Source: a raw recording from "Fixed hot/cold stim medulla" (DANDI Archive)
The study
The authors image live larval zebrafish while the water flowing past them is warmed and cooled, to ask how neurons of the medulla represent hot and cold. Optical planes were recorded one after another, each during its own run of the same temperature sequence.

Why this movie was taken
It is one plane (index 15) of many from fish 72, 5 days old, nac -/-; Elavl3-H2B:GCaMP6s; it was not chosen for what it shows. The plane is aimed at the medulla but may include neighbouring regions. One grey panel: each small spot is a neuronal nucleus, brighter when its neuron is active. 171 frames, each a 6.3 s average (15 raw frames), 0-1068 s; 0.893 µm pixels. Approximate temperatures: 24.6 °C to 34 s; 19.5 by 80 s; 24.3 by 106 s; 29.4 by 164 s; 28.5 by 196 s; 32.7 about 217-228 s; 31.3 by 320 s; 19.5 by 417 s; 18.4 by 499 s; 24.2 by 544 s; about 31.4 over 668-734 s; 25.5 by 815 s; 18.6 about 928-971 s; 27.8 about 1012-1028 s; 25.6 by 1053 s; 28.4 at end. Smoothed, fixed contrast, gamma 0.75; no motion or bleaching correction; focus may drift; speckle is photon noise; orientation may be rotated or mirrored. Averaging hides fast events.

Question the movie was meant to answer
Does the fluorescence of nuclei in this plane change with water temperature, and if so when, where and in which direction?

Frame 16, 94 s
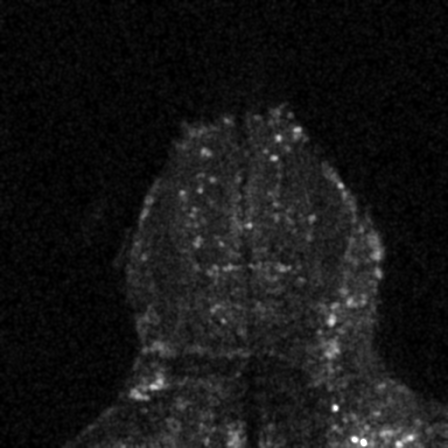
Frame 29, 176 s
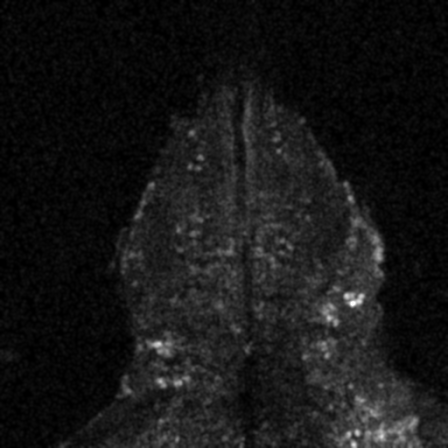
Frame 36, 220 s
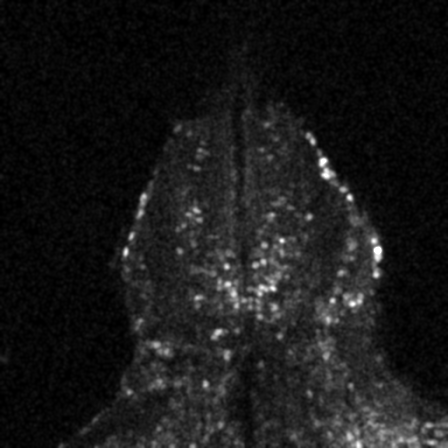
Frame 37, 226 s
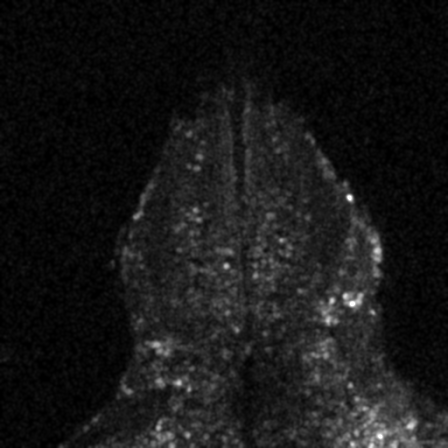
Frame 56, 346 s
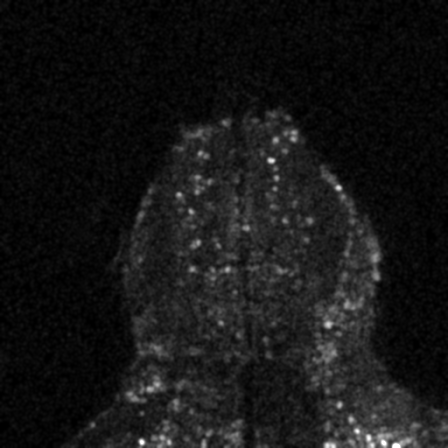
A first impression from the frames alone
Brief, stereotyped bilateral burst of one hindbrain ensemble during fast warming. Frames: dozens of nuclei light up across the midline and at both margins at 220 s and are nearly gone at 226 s. The notes record a closely matching pattern at 999 s and weaker ones at 534 s (partly matching) and 603 s. The water was about 32, 24, 23 and 25 °C, so absolute temperature does not set the event. The pattern differs from the cold-recruited set. Inference: an all-or-none premotor or escape-like ensemble, sometimes triggered by warming rate. The stronger bursts come just before the tissue extends, so a struggle could cause both the burst and the shift. The weak burst at 603 s, in steady water, shows that warming is not required.

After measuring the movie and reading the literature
Brief two-sided hindbrain burst, repeated, probably around movement
While its water was warming, a young zebrafish twice lit up overlapping sets of neurons on both sides of its hindbrain for about six seconds, probably because it was trying to move, since blur appears at similar moments in other recordings of the same fish, though the tail was not available to check.

The test this claim most needs, a tail record or the faster raw frames, was not available. What follows is what the averaged movie can show.

The first reader saw a bilateral arc of hindbrain nuclei, with chains at both margins, flash at 220 s and vanish. That is real. A related pattern returns at 999 s, with correlation 0.58 against a median of 0.05, but only 18 of the 47 nuclei defined at the first event pass threshold at the second, and 6 of 47 at each of two weak events at 534 and 603 s. So this is a partly repeated, graded response in one plane of one fish, not an all-or-none ensemble. It is also not wholly separate from the cold response: part of it is active at 974 s while the water is still cold.

The focal plane moves as the bath warms and cools. Frames with the same tissue structure do not show the arc, so a simple passage through these cells is unlikely, although drift may exaggerate how fast it disappears. Averaging to 6.3 s hides the order of movement and firing, and also turns fast movement into blur.

Warming rate alone does not set the event. Of seven warming ramps, two gave a strong burst and one, the slowest, a weak one; another event came in steady water. The fastest ramp did give a strong burst, so rate may contribute.

Movement is the best candidate. All four events in the main movie sit on or just after a smeared frame, though this was noticed before it was tested. In the three sibling planes 8 of 12 event windows are smeared, against 2.2 expected; removing slow drift leaves 6 of 12, against 1.7. In plane 5 smeared nuclei at 993 s are followed by a frame that shifts more but is sharp, which steady drift cannot produce. Against this, warming itself produces smear: compared only with other warming frames, the drift-corrected excess is borderline (p=0.051). The 603 s event has no sibling smear, regional measures in the main movie disagree, and many smears carry no burst. Fish 88 shows visible smear at 207 s that my index misses; fish 90 shows nothing clear.

I judge it about 65% likely that the arc belongs to the activity surrounding motor bouts or struggles. Command, feedback and passive displacement cannot be told apart. Motor-linked hindbrain populations in restrained larvae are already known; the nearest opened study, PMC12393609, uses the same indicator with tail tracking. What is left as new is only their appearance during some warming steps. Short transients in this dataset should be checked for motion before being read as temperature coding.

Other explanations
Response to being moved (reafferent or passive, including thermal tissue displacement), about 17%. For: drift regression weakens the smear evidence. Cannot be separated from a motor command here.

Warming-rate sensory ensemble, about 13%. For: both strong events fall in warming. Against: of 7 warming ramps, 2 give a strong burst (196-217 s, 0.18 °C/s; 981-1012 s, 0.27) and 1 a weak one (499-544 s, 0.13, the slowest); 80-106 s (0.18), 138-164 s (0.19), 628-668 s (0.15) and 1053-1068 s (0.19) give no clear core burst, maximum 0.035-0.066. The 603 s event is in steady water. A mixed dependence on rate, history and movement is not excluded; the fastest ramp does give a strong burst.

Depth crossing or drift artefact, about 5%. Against: depth-matched frames lack the arc. But structure matching is a 2D proxy, with no reference stack, and drift may exaggerate the decay.

Struggle causes the tissue extension: not supported; extension also follows the 138-164 and 628-668 s ramps without a burst.

All-or-none escape ensemble: not supported; 6 of 47 nuclei at each weak event, 18 of 47 at the second strong one.

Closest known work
Nearest: PMC12393609 (opened; preprint). Head-restrained 7-8 dpf larvae, Elavl3-H2B-GCaMP6s, two-photon with tail tracking; struggles occur during imaging and elevated motor-associated groups are mainly hindbrain. Same indicator and restraint; it has tail data, and in the passages read no thermal stimulus. Left as new: only that a partly repeated bilateral set appears during some warming steps in one fish.

PMC4841782 (opened): whole-brain imaging with fictive swimming maps swim- and turn-related hindbrain populations, including caudal hindbrain, rhombomeres 4-6 and inferior olive. Similar kind; no thermal stimulus in passages read.

PMC6134141 (opened): hindbrain activity in visually driven swimming; a medial glycinergic stripe is active at swim onset; struggles excluded.

PMC8197303 (opened): heat stress in ubiquitous-GCaMP6s larvae, no significant central nervous activation seen; different indicator expression and method.

PMC10545542 (abstract only): midbrain locomotor region recruits medullary reticulospinal neurons.

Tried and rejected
Depth crossing: structure-matched frames lack the arc. Warming rate as sufficient cause: 4 of 7 ramps give no clear core burst. All-or-none: 6 of 47 nuclei at weak events. Struggle as cause of extension: extension also without a burst. Regional smear in the main movie: inconsistent. Sibling burst rank as time-lock: events fall in the top 9%, 8%, 33% and 3% of frames, suggestive only. Smear against a warming-frame null after drift regression: p=0.051, not decisive. My first count of no equivalent in the other fish was wrong: fish 88 shows visible smear at frame 34 that the index misses.

